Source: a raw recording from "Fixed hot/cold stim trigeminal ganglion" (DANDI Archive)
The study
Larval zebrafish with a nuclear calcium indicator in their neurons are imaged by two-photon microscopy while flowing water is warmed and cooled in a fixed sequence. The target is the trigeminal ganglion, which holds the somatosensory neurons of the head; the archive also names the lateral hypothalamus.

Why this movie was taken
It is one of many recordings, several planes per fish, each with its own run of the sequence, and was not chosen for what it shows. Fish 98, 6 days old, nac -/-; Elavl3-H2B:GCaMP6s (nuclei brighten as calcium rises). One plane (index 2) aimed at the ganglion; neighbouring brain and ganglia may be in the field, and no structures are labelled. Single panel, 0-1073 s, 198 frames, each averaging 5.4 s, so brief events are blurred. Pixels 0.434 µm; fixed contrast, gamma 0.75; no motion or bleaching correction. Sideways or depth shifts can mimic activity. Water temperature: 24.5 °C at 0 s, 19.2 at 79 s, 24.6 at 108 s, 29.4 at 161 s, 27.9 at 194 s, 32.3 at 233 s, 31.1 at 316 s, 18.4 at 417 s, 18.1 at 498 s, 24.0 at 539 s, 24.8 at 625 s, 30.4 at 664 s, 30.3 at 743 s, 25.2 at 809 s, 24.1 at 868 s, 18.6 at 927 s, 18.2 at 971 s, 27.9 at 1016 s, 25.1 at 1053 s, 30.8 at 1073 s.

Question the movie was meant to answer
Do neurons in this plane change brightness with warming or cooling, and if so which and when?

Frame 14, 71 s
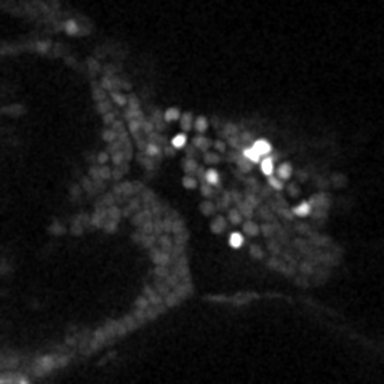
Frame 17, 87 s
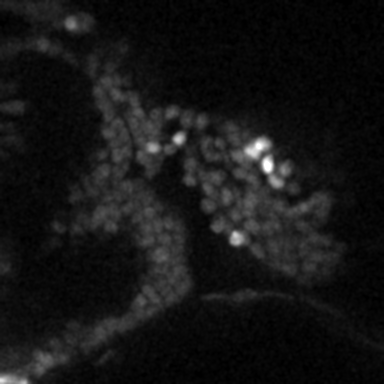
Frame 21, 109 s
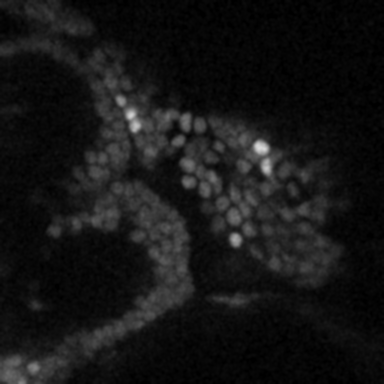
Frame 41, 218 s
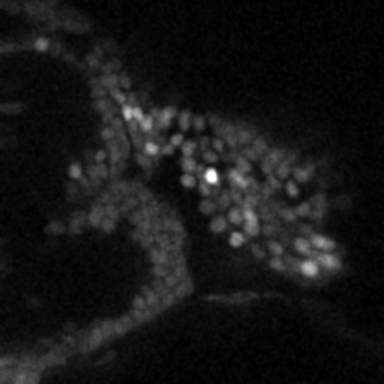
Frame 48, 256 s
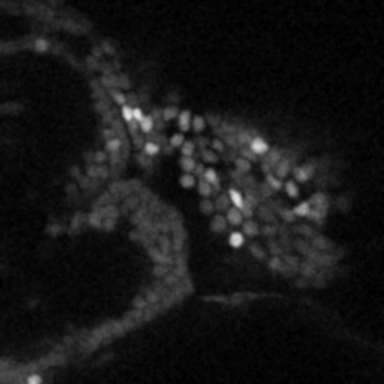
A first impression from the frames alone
Two brain-side neurons respond to cooling according to the temperature it starts from. Seen: the notes call both cells 'the neuron near the brain', but the contact sheets show two positions. The inner cell is bright at 60-71 s and raised at 915-948 s, both in falls from about 24 °C. The cell against the brain is bright at 349-425 s and 795-822 s, both in falls from above 30 °C, and is weak at 60-71 s. The inner cell stays near its neighbours at 398-425 s although the water reaches 18.4 °C, colder than when it fired before. Inference: a fixed threshold near 22 °C does not explain this. The starting temperature, or adaptation during the earlier part of the long fall, may set which cooling neurons are available, so the ganglion could report cooling relative to a recent baseline. The plane had shifted at 398-425 s, so loss of focus is the main alternative.

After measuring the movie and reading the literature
Drift hides a cold cell; neighbour follows warmth
Of two neighbouring cells at the brain edge of one young zebrafish's facial sensory ganglion, one is activated by cold but leaves focus during the long cooling and the other brightens during warmth, so the movie cannot show that cells choose coolings by their starting temperature.

The needed test comes first: does the inner cell (I) fire during the long fall when viewed at an equal depth? It cannot be run. Of 12 main-movie frames at 368-435 s, one has a warm frame of the same movie at its depth. As the water cools the plane moves toward the next plane recorded in the same fish, and a quiet neighbour dims about fourfold. Imaging one plane could therefore produce I's silence at 398-425 s.

The reader was right that these are two cells. They lie about 12 µm apart and are visible together, with raw peaks at the reported times.

The cell against the brain (B) is not mainly a cooling cell. At equal depth it exceeds every neutral or cold frame in 14 of 14 matched warm-plateau frames of this run and 11 of 11 of the plane 3 run. It rises further early in cooling in this run, but not in plane 3, and a change of slope appears at only one of the two cooling onsets. I infer a warm-driven cell whose signal outlasts the warmth; a small added cooling response is not excluded.

Evidence against my reading concerns I. An earlier baseline pooled over both runs suggested that I responded 1.6-2 times in the long fall. Using only this movie's frames, that disappears: at 18 °C after the long fall I is 1.05 (2 of 7 frames above all matches) and 1.24 (3 of 6), against 2.92 in the first fall (6 of 6) and 1.9-2.4 in the last (11 of 11). At equal depth the last hold exceeds the long-fall hold in 15 of 15 pairs. Focus does not explain this. Time does remain a confound: no pair also matches time since reaching the cold, and the warm matches near one depth come from a cooling period.

Against the reader's reading, the same cell in the plane 3 run is raised after the same long fall in 12 of 12 matched frames, 1.6-2.4 times, visibly so. A starting-temperature rule should hold in both runs. In three other fish no selective cell was established; 23 of 26 candidates also passed for the long fall, without depth correction.

What is seen is one cold-activated and one warm-driven cell in one fish. Adaptation, indicator decay and dependence on starting temperature are untested. No source paper was found. The nearest opened study, in mouse ganglia, found thresholds largely independent of cooling protocol (PMC6397562); adaptation of cold endings is also described (PMC4591370). The result is a modest case of known kinds of cell, seen through drift.

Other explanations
1) Starting temperature or recent warmth lowers I's response (reader's reading), about 15%. For: 15 of 15 equal-depth pairs weaker after the long fall in the main movie. Against: plane 3, same cell and sequence, 1.6-2.4 times baseline in 12 of 12 matched frames; N is one direct fall from 31 to 18 °C per run; starting temperature, duration, order and time in cold are confounded. The fall at 743-809 s ends near 25 °C, so it says little about I.
2) Adaptation of I in the cold, without a role for starting temperature: part of the main explanation. For: longer time in the cold in the weaker frames. Against: plane 3 is highest late, at 500-512 s; in the main movie 475-512 s is not lower than 435-475 s. Not separable: 0 pairs match both depth and time.
3) I gave no response to the long fall in this run, whatever the reason, about 25% and overlapping 1 and 2. For: own-movie ratios 1.05-1.24. Against: 325-368 s is 1.27 (6 of 8 above matches) and plane 3 responds.
4) B's brightening is only drift into its brighter depth, about 5%. For: B is brightest deeper and bright in frame 1. Against: all matched plateau frames in both runs are above neutral/cold frames at equal depth.
5) B adds a true cooling response to its warm response, about 15%. For: main ratio goes 2.39 to 3.03 and 2.02 to 2.68, and slope rises at 316 s. Against: no kink at 743 s; plane 3 goes down (1.91 to 1.60, 1.96 to 1.50), though deeper and sometimes at the display ceiling.
6) One neuron displaced: excluded, both visible together.

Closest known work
Nearest opened: PMC6397562 (passages): in vivo GCaMP3 in mouse DRG; cold-sensitive neurons with discrete thresholds, adapting or graded, activation largely unchanged between a drop from 32 °C and a 5 °C staircase; the authors argue for absolute threshold over relative change. Same: imaged cold sensory neurons and the same question. Differs: mouse DRG, fast steps; it disfavours the reader's inference.
PMC4591370 (passages): model of mouse corneal cold endings with TRPM8 desensitisation; peak firing depends on cooling rate against adaptation. Same: history-dependent cold response. Differs: nerve-terminal model. It cites Fujita et al. 2013, on ambient temperature and TRPM8 threshold (title only, not opened).
PMC12151342 (passages): zebrafish thermal behaviour with sensorimotor feedback; no trigeminal cooling cells in those passages.
PMC10423815 (not opened): head mechanosensory responses in larval zebrafish.
Left as new: only one cold and one warm cell in one zebrafish ganglion, without established history dependence.

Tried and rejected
Rigid registration alone left depth drift. A first local registration failed on a library argument, replaced by brute-force correlation. Raw comparison across falls rejected because quiet neighbours dim up to fourfold. A joint one-dimensional depth axis worked. The pooled baseline across both runs is withdrawn as evidence for I in the main movie: a check shows a gap between runs for I that N1 and N3 mostly lack. Its plane-3 and last-fall results hold with own-movie baselines. Pairing frames by both depth and time in cold gave 0 pairs. The screen of other fish has no depth correction and loose thresholds; a few cells there look weak in the long fall, some at brain positions. B-like cells passing a loose screen in other fish (3, 7, 0, 1) were not verified by eye.
Processing: frames are 5.4 s averages, so brief firing is blurred; gamma and one fixed contrast clip I's first peak; 1.2 px smoothing can leak light between touching nuclei (N1 rises to 2.0 beside I in the first fall). These cannot create the two distinct positions or the slow warm rise of B. Single-plane imaging with depth drift can create I's apparent silence in the long fall.

